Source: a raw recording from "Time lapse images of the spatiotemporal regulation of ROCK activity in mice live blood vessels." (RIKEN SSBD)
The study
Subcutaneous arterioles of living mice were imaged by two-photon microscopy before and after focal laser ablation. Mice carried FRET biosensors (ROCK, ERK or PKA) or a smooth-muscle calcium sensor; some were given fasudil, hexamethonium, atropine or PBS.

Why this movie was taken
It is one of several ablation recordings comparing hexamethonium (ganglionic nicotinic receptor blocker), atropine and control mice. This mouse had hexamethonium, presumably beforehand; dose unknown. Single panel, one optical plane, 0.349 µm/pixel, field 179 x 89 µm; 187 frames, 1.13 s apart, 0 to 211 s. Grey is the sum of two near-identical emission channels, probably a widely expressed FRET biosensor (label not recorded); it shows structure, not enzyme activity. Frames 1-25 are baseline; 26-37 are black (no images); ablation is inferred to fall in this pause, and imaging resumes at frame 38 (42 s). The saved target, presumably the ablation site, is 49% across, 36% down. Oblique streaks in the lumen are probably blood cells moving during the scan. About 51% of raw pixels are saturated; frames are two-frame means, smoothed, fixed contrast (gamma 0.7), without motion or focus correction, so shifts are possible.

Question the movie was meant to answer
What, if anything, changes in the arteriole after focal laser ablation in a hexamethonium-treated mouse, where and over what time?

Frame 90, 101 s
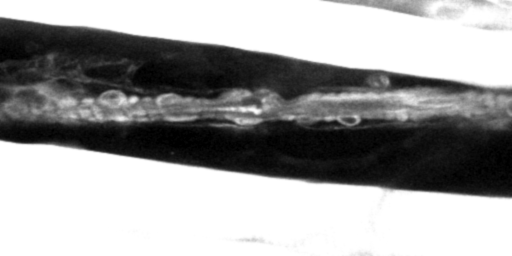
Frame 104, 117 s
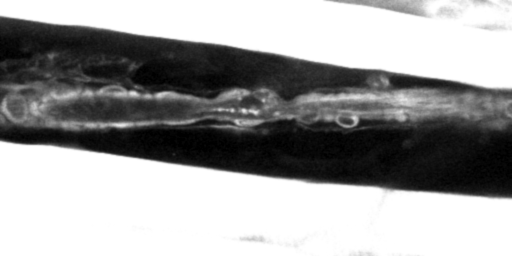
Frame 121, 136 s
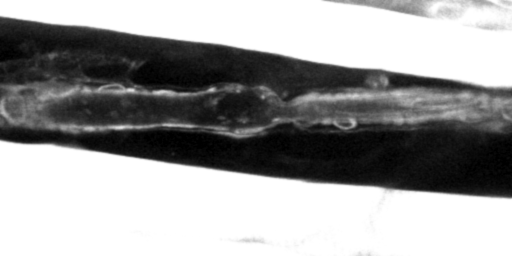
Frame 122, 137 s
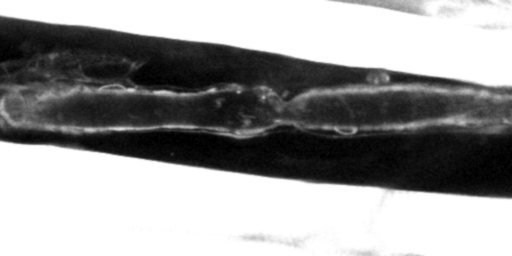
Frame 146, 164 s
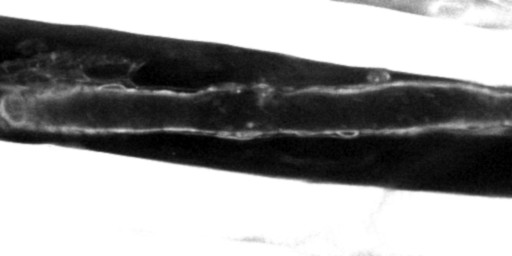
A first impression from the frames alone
The far segment refills too fast for the inflow seen from the mesh side, so blood may have entered from its other end. Frames: between 136 and 137 s the far lumen goes from a slit to about 10 µm wide over roughly 70 µm of vessel. By 138 s small bodies are spread along it, while the waist is only about 3 µm wide at 137 s. Inference from geometry: this is a volume of several picolitres (about 5,000 µm³ if round). Just before, mesh-side particles drifted at 2-3 µm/s in a lumen of about 10 µm, which delivers only about 200 µm³/s. Either a jet of hundreds of µm/s crossed the waist within one frame interval, or blood entered from the far end through a collateral or downstream connection. Back-filling would mean the segment was opened by pressure from the side thought to be downstream. That would explain why it opened independently of the waist.

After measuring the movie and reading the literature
Collapsed arteriole snaps open, probably filled through pinch
After laser injury a closed stretch of one mouse arteriole opened within about a second, and particles in the blood just afterwards were moving forwards and slowing down on both sides of the pinch, so filling from the far end is not needed to explain it.

What could not be tested comes first: the burst lasts about one frame, and no particle could be followed through it. Its direction is inferred from what follows.

After focal ablation this arteriole closed on both sides of the wound and reopened in pieces, mesh side at about 116 s, far side at 137 s. The first reader saw that the far segment filled faster than the slow mesh-side drift could supply, and proposed that blood came in from the other end.

The rapid opening is real. Inner width at one far position rises from 3.7 to 11.1 µm over frames 120-122, and outer volume grows by about 5300 µm³ over 59 µm, two thirds of it in one 1.13 s interval. Tissue edges hardly move, and averaging two raw frames could only blur the onset.

The inference does not follow, because it takes the drift before the event as the flow during it. Between frames 121 and 122 the mesh-side particles lose their common motion: no shift fits more than 1 of 7, against 6 of 10 and 4 of 7 in the two intervals before. So something fast happened on that side too. Just after, both mesh particles that can be followed (2 of 2) move towards the waist and slow from 16 and 11 to about 4 µm/s. In the far segment, 2 of 4 particles can be ordered, and both move away from the waist and stop within a frame. Back-filling predicts the opposite. Inflow from one near-wall particle (about 1190, 550, 380 µm³ per interval) covers the remaining growth (770, 370, 90). The main step would need a waist jet of roughly 220-410 µm/s, which by estimate takes under 1 mmHg.

Against this reading: two spots remain in frame 122 that may have moved less than required; frame 121 darkens first away from the waist; far particles pause or step slightly back between frames 124 and 125, and some ambiguous correlation peaks are negative.

Best reading, about 80%: a relaxing segment opened at a threshold and filled forwards through the waist. Direction rests on four particles in one event; the threshold is untested. The mesh side opened about as abruptly, and 1 of 5 other movies shows a fast opening, without direction. No drug effect can be read from this.

The source paper was not found. Transient constriction on both sides of an ablation (PMC11021487) and threshold reopening (PMC12941644) are known; only the second-scale detail is left as new.

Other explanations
1. Back-filling from the far end as the main source (the reader's idea). For: direction in the burst is unmeasured; the far segment does not open first next to the waist. Against: 2 of 2 mesh and 2 of 2 orderable far particles move forward just after, with matching sizes and decay; the reported mismatch used the pre-event drift as the flow during the event. About 8%.
2. Filling from both ends in the first half second. For: as above, and the opening runs to the field edge. Against: no particle seen entering from the far end. About 8%.
3. Lumen already open out of plane, or a z-shift. For: single plane; a nucleus beside the vessel moves a little. Against: outer diameter grows about 25% on both sides, edges nearly still, and particle flow changes in the same frame. About 4%.
4. Mesh particles pushed backward by the burst, with a forward rebound: not directly excluded, since the burst is undersampled; counted in rival 1.

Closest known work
Nearest: PMC11021487 (passages opened). Laser ablation of mouse dorsal-skin vessels gives acute constriction upstream and downstream that resolves in a few minutes; collateral flow reversal is described over days and in a model. Same: transient spasm on both sides of an ablation, possible collateral supply. Different: in the passages read, no second-scale refilling and no particle test of direction.
PMC12941644 (passages opened): critical closing pressure as a tone-dependent threshold, with beds reopening one by one. Same: threshold and sequential reopening. Different: whole beds in shock, no single-vessel imaging.
PMC11406265 and PMC9481242 (search openings only): constriction after capillary laser injury, and optogenetic arteriole constriction.
Left as new: only the second-scale description of one refilling event.

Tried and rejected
Texture cross-correlation was reliable before the event (r 0.5-0.8 for frames 116-121) but ambiguous across it: mesh 121-122 +70 (r 0.45), mesh 122-123 -74 (r 0.38), far 122-123 -64 (r 0.45) and +22 (0.43), far 123-124 -65 (r 0.60). Some of these are negative; they come from few spots in little overlap and were not used either way. Sparse matching for the far side 122-123 favours +20 to +36 px (3 of 5), with chance matches likely. A loose survival count is less striking than the common-shift test: 3 of 7 spots have a possible partner from 121 to 122, against 5 of 6 and 5 of 6 before; it is also low later (2 of 4 from 123) because particles leave the window. Within-frame autocorrelation outside frame 123 gave no steady doublet spacing. Mesh-side width at x=110 and 140 grew slightly in frame 122 (by about 1 px), which neither supports nor excludes draining. Pocket particles at x=215-250 stay put but look attached, so they were not counted against a jet. The curved line in frame 122 was left uninterpreted.

